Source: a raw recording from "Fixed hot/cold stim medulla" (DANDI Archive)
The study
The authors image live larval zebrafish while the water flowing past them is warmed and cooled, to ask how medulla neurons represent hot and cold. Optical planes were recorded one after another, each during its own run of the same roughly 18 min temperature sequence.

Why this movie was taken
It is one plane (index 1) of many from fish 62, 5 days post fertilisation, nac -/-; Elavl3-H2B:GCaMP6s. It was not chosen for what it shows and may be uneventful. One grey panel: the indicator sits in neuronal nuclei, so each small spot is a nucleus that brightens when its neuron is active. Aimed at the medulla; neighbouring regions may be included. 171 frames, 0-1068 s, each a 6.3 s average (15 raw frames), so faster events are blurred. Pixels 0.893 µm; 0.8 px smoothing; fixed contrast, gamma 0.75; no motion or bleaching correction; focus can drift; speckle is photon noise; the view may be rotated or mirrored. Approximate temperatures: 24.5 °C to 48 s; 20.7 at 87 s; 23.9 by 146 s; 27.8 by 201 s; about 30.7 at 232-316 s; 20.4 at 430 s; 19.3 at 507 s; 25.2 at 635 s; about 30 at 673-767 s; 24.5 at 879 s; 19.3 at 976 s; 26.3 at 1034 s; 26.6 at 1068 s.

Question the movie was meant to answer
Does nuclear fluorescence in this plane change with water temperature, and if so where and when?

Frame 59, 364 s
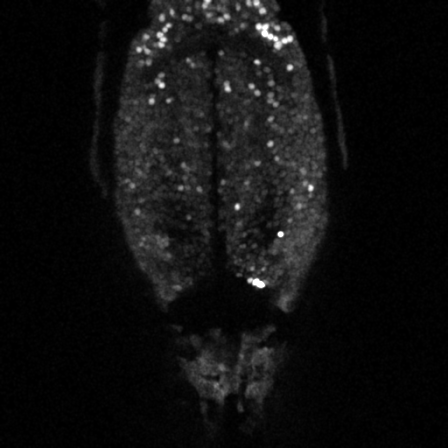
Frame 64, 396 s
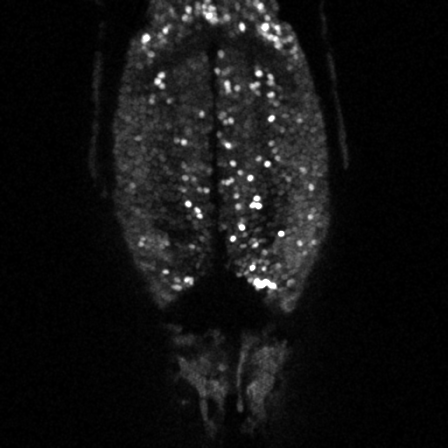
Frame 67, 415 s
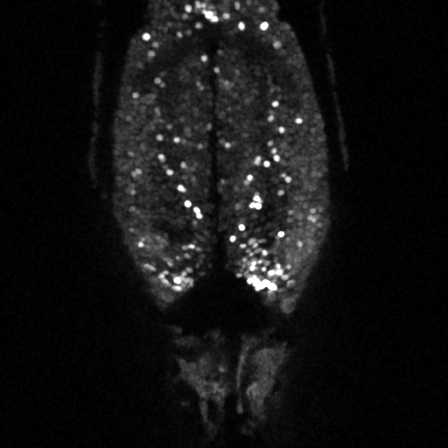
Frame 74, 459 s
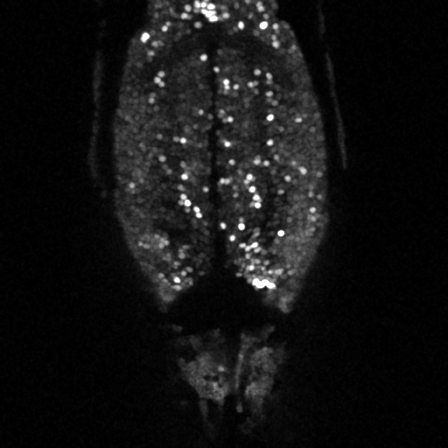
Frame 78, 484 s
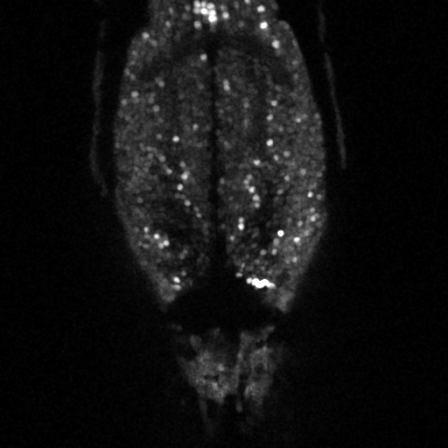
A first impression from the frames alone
A gap-edge population ignites in only one of three coolings and spreads inward over tens of seconds. Frames: a few nuclei at the very edge become intense at 352-364 s, the group widens by 396 s and fills a broad patch by 415-427 s, and a weaker partner across the midline follows by 390-415 s. The core outlasts the surround. The group stays dim in the first cooling and in the third, although the third reaches a similar temperature and a similar tissue look. Inference: the drive may need the preceding hot plateau plus one long fast ramp, since the third cooling was interrupted by slow drift near 25 °C. The slow outward recruitment would also suit a modulatory or glial spread, local recurrent excitation, or abnormal hyperactivity. The cells may be cerebellar-type granule cells or ventricle-bordering neurons; identity is unknown.

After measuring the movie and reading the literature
Brain-edge cells flare in only some cold spells
In one imaging plane of one young zebrafish, 48 of 61 nerve-cell nuclei at the edge of a hindbrain gap lit up in one cooling and not in two others, for a reason this recording cannot settle.

First, what failed or could not be run. Whether history or state decides the flare needs the same cells through repeated ramps with and without a hot hold, plus behaviour; one run per plane exists. The only state proxy, whole-field activity, was not raised at the flare (1.07-1.08x). Plane 4 cells could not be matched to these. The spread test succeeds on one side only.

What is seen: as the water cools from 31 to 20 C, a few nuclei at the right rim of the gap brighten at about 350 s; others join over about 100 s, and a weaker left group follows over about 50 s. In equal windows, 24 of 33 right and 24 of 28 left nuclei respond in this cooling only, and none in the first or third only. Patch means reach 5.3 and 3.4 times baseline, against 1.2-1.4 in the other coolings. Cold reached the fish each time: 93 of 388 ROIs in the plane respond to all three coolings.

Could processing make this? Averaging over 6.3 s cannot create a flare lasting about 100 s, but can hide a fast front. Fixed contrast clips 11% of right-patch pixels at the peak. There is no motion correction and the depth shifts with temperature. Frames with matching tissue have a dim patch, although matches at frames 64 and 68 are weaker (0.91, 0.86) and the second depth check discriminates poorly. Drift may affect which outer nuclei appear, not the main rise.

The spread: right onset rises with distance from the first cell (rho about 0.5); left does not; neighbours are not reliably similar; a coarser ROI set gave no right-side trend. The fitted slope is about 0.04 mm/min, far below the 2-6 mm/min quoted for spreading depolarisation.

The cause is untested. Against a general history rule, plane 4 edge cells favour the third cooling (8 of 16 left respond in it only; the right is mixed, 3 of 16 cooling 2 only and 1 of 16 cooling 3 only), and fish 71 and 95 favour other coolings. For it, planes 10 and 14 favour cooling 2. The ramps have similar rates, so size and duration, not speed, remain candidates.

The nearest paper opened, PMC8996001, reports a cooling-induced calcium surge in larval zebrafish hindbrain at 11 C, with z drift. Cooling-evoked hindbrain calcium is thus known. What is left is a local edge group, at about 20 C, active in one of three coolings, in one plane of one fish. Cell identity is unknown.

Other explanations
1. History: preceding hot hold plus long ramp, about 25%. For: 48 of 61 nuclei here; cooling-2-only ROIs lead in planes 10 (25 vs 12 and 7) and 14 (31 vs 11 and 14). Against: plane 4 (6 vs 32 cooling-3-only), fish 71 (4 vs 36), fish 95 (20 vs 50 cooling-1-only). The plane 4 edge cells could not be matched to these (best image correlation 0.47-0.52, against 0.70-0.79 within this plane), so they do not refute it for these cells. Ramp rates are similar, about 0.10, 0.09, 0.08 C/s: cooling 2 is longer, not faster.
2. Cold calcium surge or stress, related to that in PMC8996001, about 15%. For: hindbrain calcium rises with cooling, and cooling-linked z drift, are reported there. Against: that surge was at cooling to 11 C and is described for the recorded areas; here it is local, at about 20 C, and absent in two coolings.
3. Spreading depolarisation or glial/modulatory front, about 5%. Fitted right-side slope 1.35 s/um is about 0.04 mm/min, far below the 2-6 mm/min quoted in a check, and absent on the left. No glial signal was recorded.
4. Local hyperactivity or photodamage, about 7%: untested.
5. Depth drift making the main flare, about 3%: the matched-frame test is against it; drift may still shape which outer nuclei appear at frames 62-73.

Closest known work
PMC8996001, opened (passages): the nearest. Two-photon calcium imaging in larval zebrafish; gradual cooling to 11 C gave a calcium surge in pretectum and hindbrain, with onset mapped pixel by pixel, z drift from cooling, and the authors suggest failing calcium efflux. Same: cooling-induced hindbrain calcium rise in larvae with drift. Different: colder, anaesthesia setting, not described as an edge ensemble and not compared across repeated coolings. Left as new: a packed edge group at about 20 C active in one of three coolings.
PMC4917734, opened (passages): moderate cortical cooling in mice gives an active state; different brain area and animal.
Not opened, abstract openings only: PMC9831669 (mouse spinal cold circuit), PMC12540463 and PMC10445687 (spreading depolarisation).

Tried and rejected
Depth drift as the cause: rejected for the main flare. Travelling front: right only, sensitive to which ROIs are used. History across all ROIs: direction differs among movies. Whole-field activity as a state proxy: does not accompany the flare here. Matching plane 4 cells to this plane: failed. Positive controls: 93 of 388 ROIs respond in all three coolings and the trio responds in each. Earlier unequal windows were replaced by equal ones. My earlier claim that run-to-run state probably decides ignition, and that no close paper exists, is withdrawn.

